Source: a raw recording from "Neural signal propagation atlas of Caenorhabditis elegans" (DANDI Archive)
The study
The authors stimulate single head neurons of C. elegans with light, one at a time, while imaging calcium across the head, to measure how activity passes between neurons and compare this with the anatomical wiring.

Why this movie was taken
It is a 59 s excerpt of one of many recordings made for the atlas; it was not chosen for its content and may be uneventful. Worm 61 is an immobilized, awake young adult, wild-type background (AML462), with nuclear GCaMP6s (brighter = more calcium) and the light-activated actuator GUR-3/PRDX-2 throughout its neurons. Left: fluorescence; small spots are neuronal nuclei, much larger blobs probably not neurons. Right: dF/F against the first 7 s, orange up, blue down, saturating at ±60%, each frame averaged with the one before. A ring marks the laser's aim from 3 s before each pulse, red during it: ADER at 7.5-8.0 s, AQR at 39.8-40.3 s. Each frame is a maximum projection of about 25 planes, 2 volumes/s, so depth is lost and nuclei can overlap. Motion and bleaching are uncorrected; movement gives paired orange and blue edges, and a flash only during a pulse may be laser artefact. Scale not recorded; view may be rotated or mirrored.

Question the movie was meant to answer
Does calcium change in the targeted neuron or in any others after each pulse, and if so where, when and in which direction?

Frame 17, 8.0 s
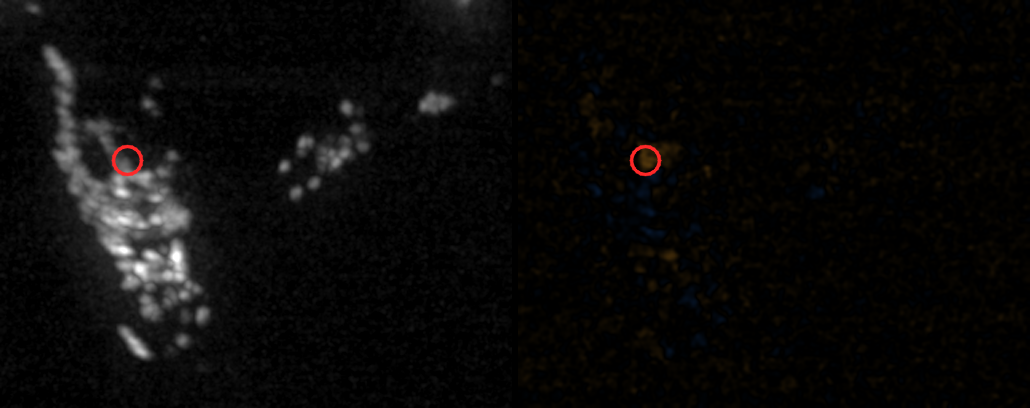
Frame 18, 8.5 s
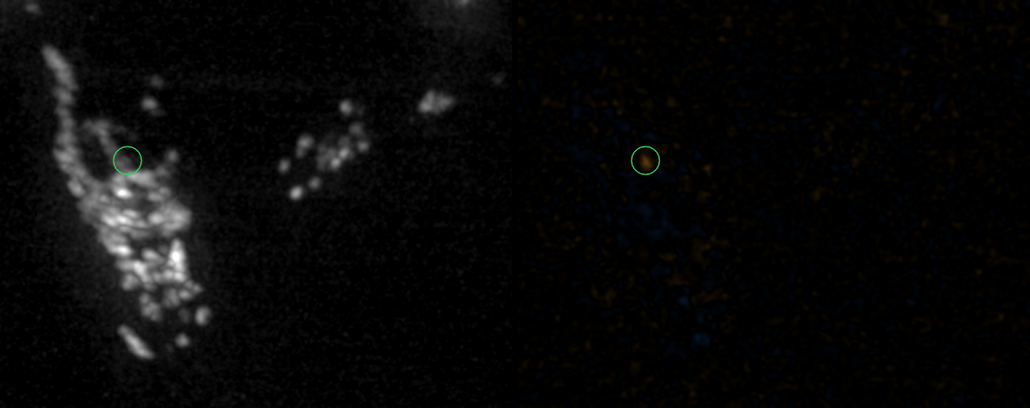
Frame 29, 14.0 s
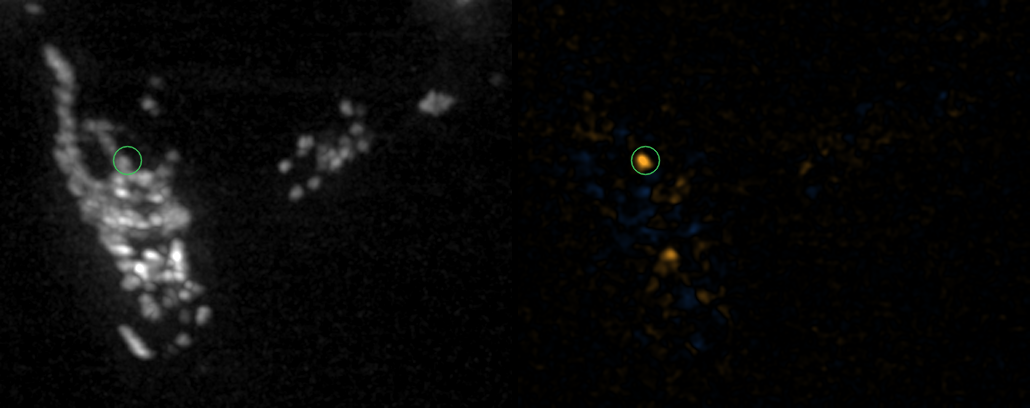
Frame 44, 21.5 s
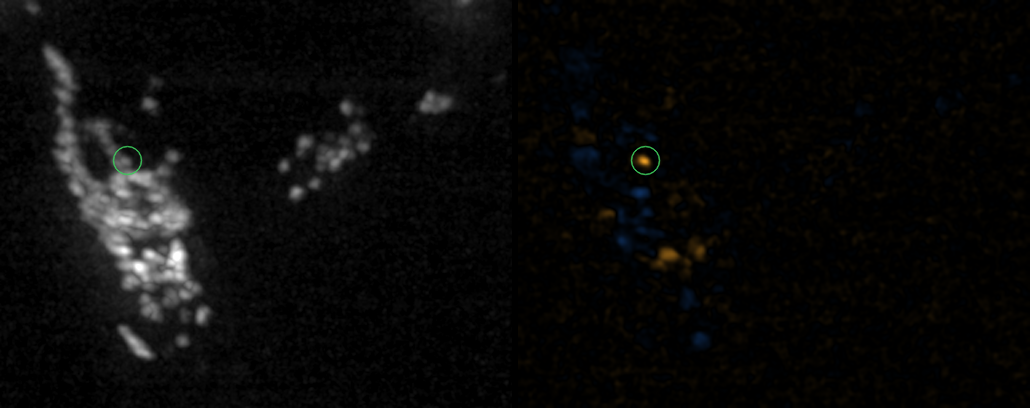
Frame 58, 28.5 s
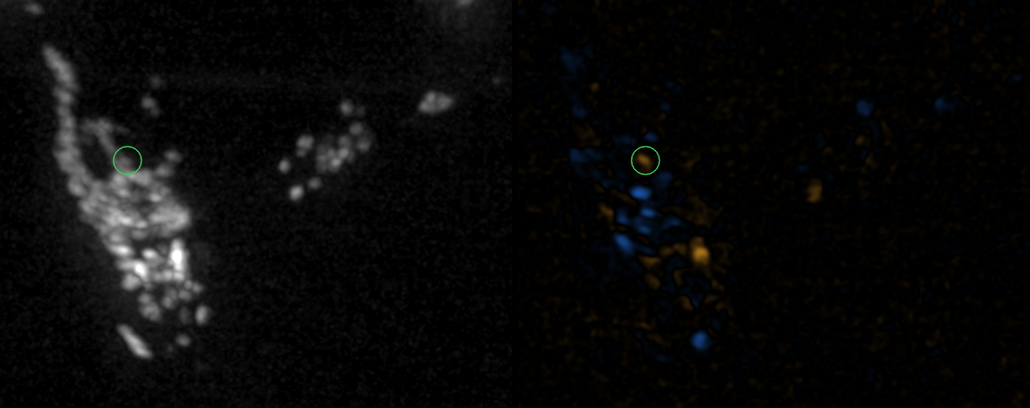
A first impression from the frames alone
ADER's main calcium rise comes about four seconds after its pulse, then is abrupt and long-lasting. Frames: a small signal at 8.0-8.5 s is nearly gone by 9.5 s. The nucleus is only weakly raised at 10-11 s, then more than doubles within about one second at 11.5-12 s. It stays high to about 19 s and is near rest by 35 s. Knowledge: GCaMP6s and nuclear entry cause lag, but usually smooth the rise and do not produce a quiet gap followed by a jump. Inference: slow build-up of peroxide or GUR-3/PRDX-2 current to a threshold, a regenerative calcium event, or recurrent excitation from another cell returning to ADER. If ADER can fire this late, follower latencies should be measured from its calcium onset and not from the light. One pulse cannot exclude a spontaneous event.

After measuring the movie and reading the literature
A targeted neuron lights up seconds after the laser
In one trial, a worm neuron hit by a half-second laser pulse brightened slightly at first and reached half of its peak about four seconds later, fading over roughly 25 seconds; whether it built up smoothly or fired late cannot be told, and one of six clear responses in other worms was slower still.

What cannot be tested comes first. There is one ADER pulse in one worm, no opened movie targets ADE, and there is no control without light or actuator. The cause and reproducibility of the late rise are therefore untested.

What is seen is a late rise in the targeted nucleus. ADER, a dopaminergic sensory neuron (established knowledge), rests at 13.7 +/- 1.0 counts, is at dF/F 0.41 at 10.9 s and 1.11 at 11.9 s, and nears rest at 35 s. Half of peak comes 4.2 s after pulse onset. None of 60 sham spots matched it, and the only larger step among 78 sites was the drawn ring.

The gap is not quiet in my best measurement. The three frames after the pulse are 2.5 counts above rest and the next three 4.8, with four ring-free backgrounds agreeing. Earlier background choices made the first three frames non-significant, but those patches overlapped the ring. The signal during the pulse is partly laser haze.

The jump is undecided. A smooth, accelerating rise and a delayed onset with a pedestal tie in all five versions tried; only an immediate exponential rise is rejected. A smooth rise gives a step as large as observed in 39% of simulations, or 4% with smaller noise. The latter speaks for a real jump.

Is this special to ADER? In five other movies, 9 of 10 targets exceed sham spots, but only 6 are strong enough for timing. Their half-rises run from 1.4 to 7.4 s; 3 of 6 exceed 3 s, one of them at the ring's edge, and 1 of 6 (IL1) is slower than ADER. ADER is thus at the slow end of these six, not outside them. My ROI picker favoured pixels that rose 2-8 s after the pulse, which biases all these times late.

I give 65% to a slow autoresponse, 15% to a threshold event, 8% to network excitation (a search of 78 sites found no convincing early riser), 7% to chance and 5% to overlap or artefact. Mechanism is inference.

Processing matters. Maximum projection can merge cells at different depths; 1-px and 3-plane smoothing can spread light; two volumes per second cannot resolve faster onsets; a 59 s excerpt hides ADER's spontaneous rate. Two-frame averaging affects only the right panel, which I did not use. None of these readily creates a twofold, nucleus-confined rise, but they could blur a jump or hide a depth overlap.

The nearest paper, the source, already names autoresponse variability and computes kernels from the stimulated neuron's activity. Only this single time course is left as new.

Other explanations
1. Threshold or regenerative event after sub-threshold drive, 15%. FOR: 0.41 to 1.11 in 1 s; delayed + pedestal ties (best or within 0.5 AIC); ASEL precedent. AGAINST: smooth curve fits as well; N=1, no all-or-none distribution.
2. Recurrent or network excitation, 8%. Tested in a check: of 78 other projected sites, 2 pass z>3 and dF/F>0.1 in frames 18-23; one is the drawn ring, the other (169,274) is z 3.6, 0.11; (183,294) is borderline (z 3.0, 0.21). About what could arise by chance in 78 sites, but not excluded; a weak or overlapped driver would be missed.
3. Spontaneous transient coinciding with the pulse, 7%. AGAINST: no other real site in 78 has a comparable step; onset follows an aimed pulse. FOR: one pulse; ADER's spontaneous rate is unknown from 59 s.
4. Another cell at a different depth in the same projected spot, or artefact, 5%. AGAINST artefact: shifts small, several ROI sizes and backgrounds agree on the late rise. Depth cannot be tested here.

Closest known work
Nearest: PMC10632145 (opened in part): same data and method, autoresponse variability stated; ADER latency not found. PMC11228852, TWISP (opened in part): same strain; actuator mechanism unknown, second messengers or direct channel; states GUR-3 transients have rise and fall times like odour responses; no single-trial latency in what I read. PMC9521893 (passages): GUR-3/PRDX-2 responses in I2, LITE-1 in PHA; other cells. PMC6401061 (passages): all-or-none depolarisation in ASEL; other cell and stimulus. Bhatla and Horvitz 2015, PMC4408612: not openable. Left as new: only the single ADER time course.

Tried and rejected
My first spontaneous-event scan omitted the ADER spot, so it had no positive control; replaced by a check. In-ring backgrounds in checks overlapped the ring line; replaced by a check. Immediate exponential rise rejected. Motion and duplicate frames rejected. Site (124,147) as an early driver rejected: ring drawing. AINL as clean replicate dropped. ASJL in worm 87: no response above sham. RMDDL and unidentified target: too weak for timing. Literature searches for ADE latency and GUR-3 onset delay found nothing direct.

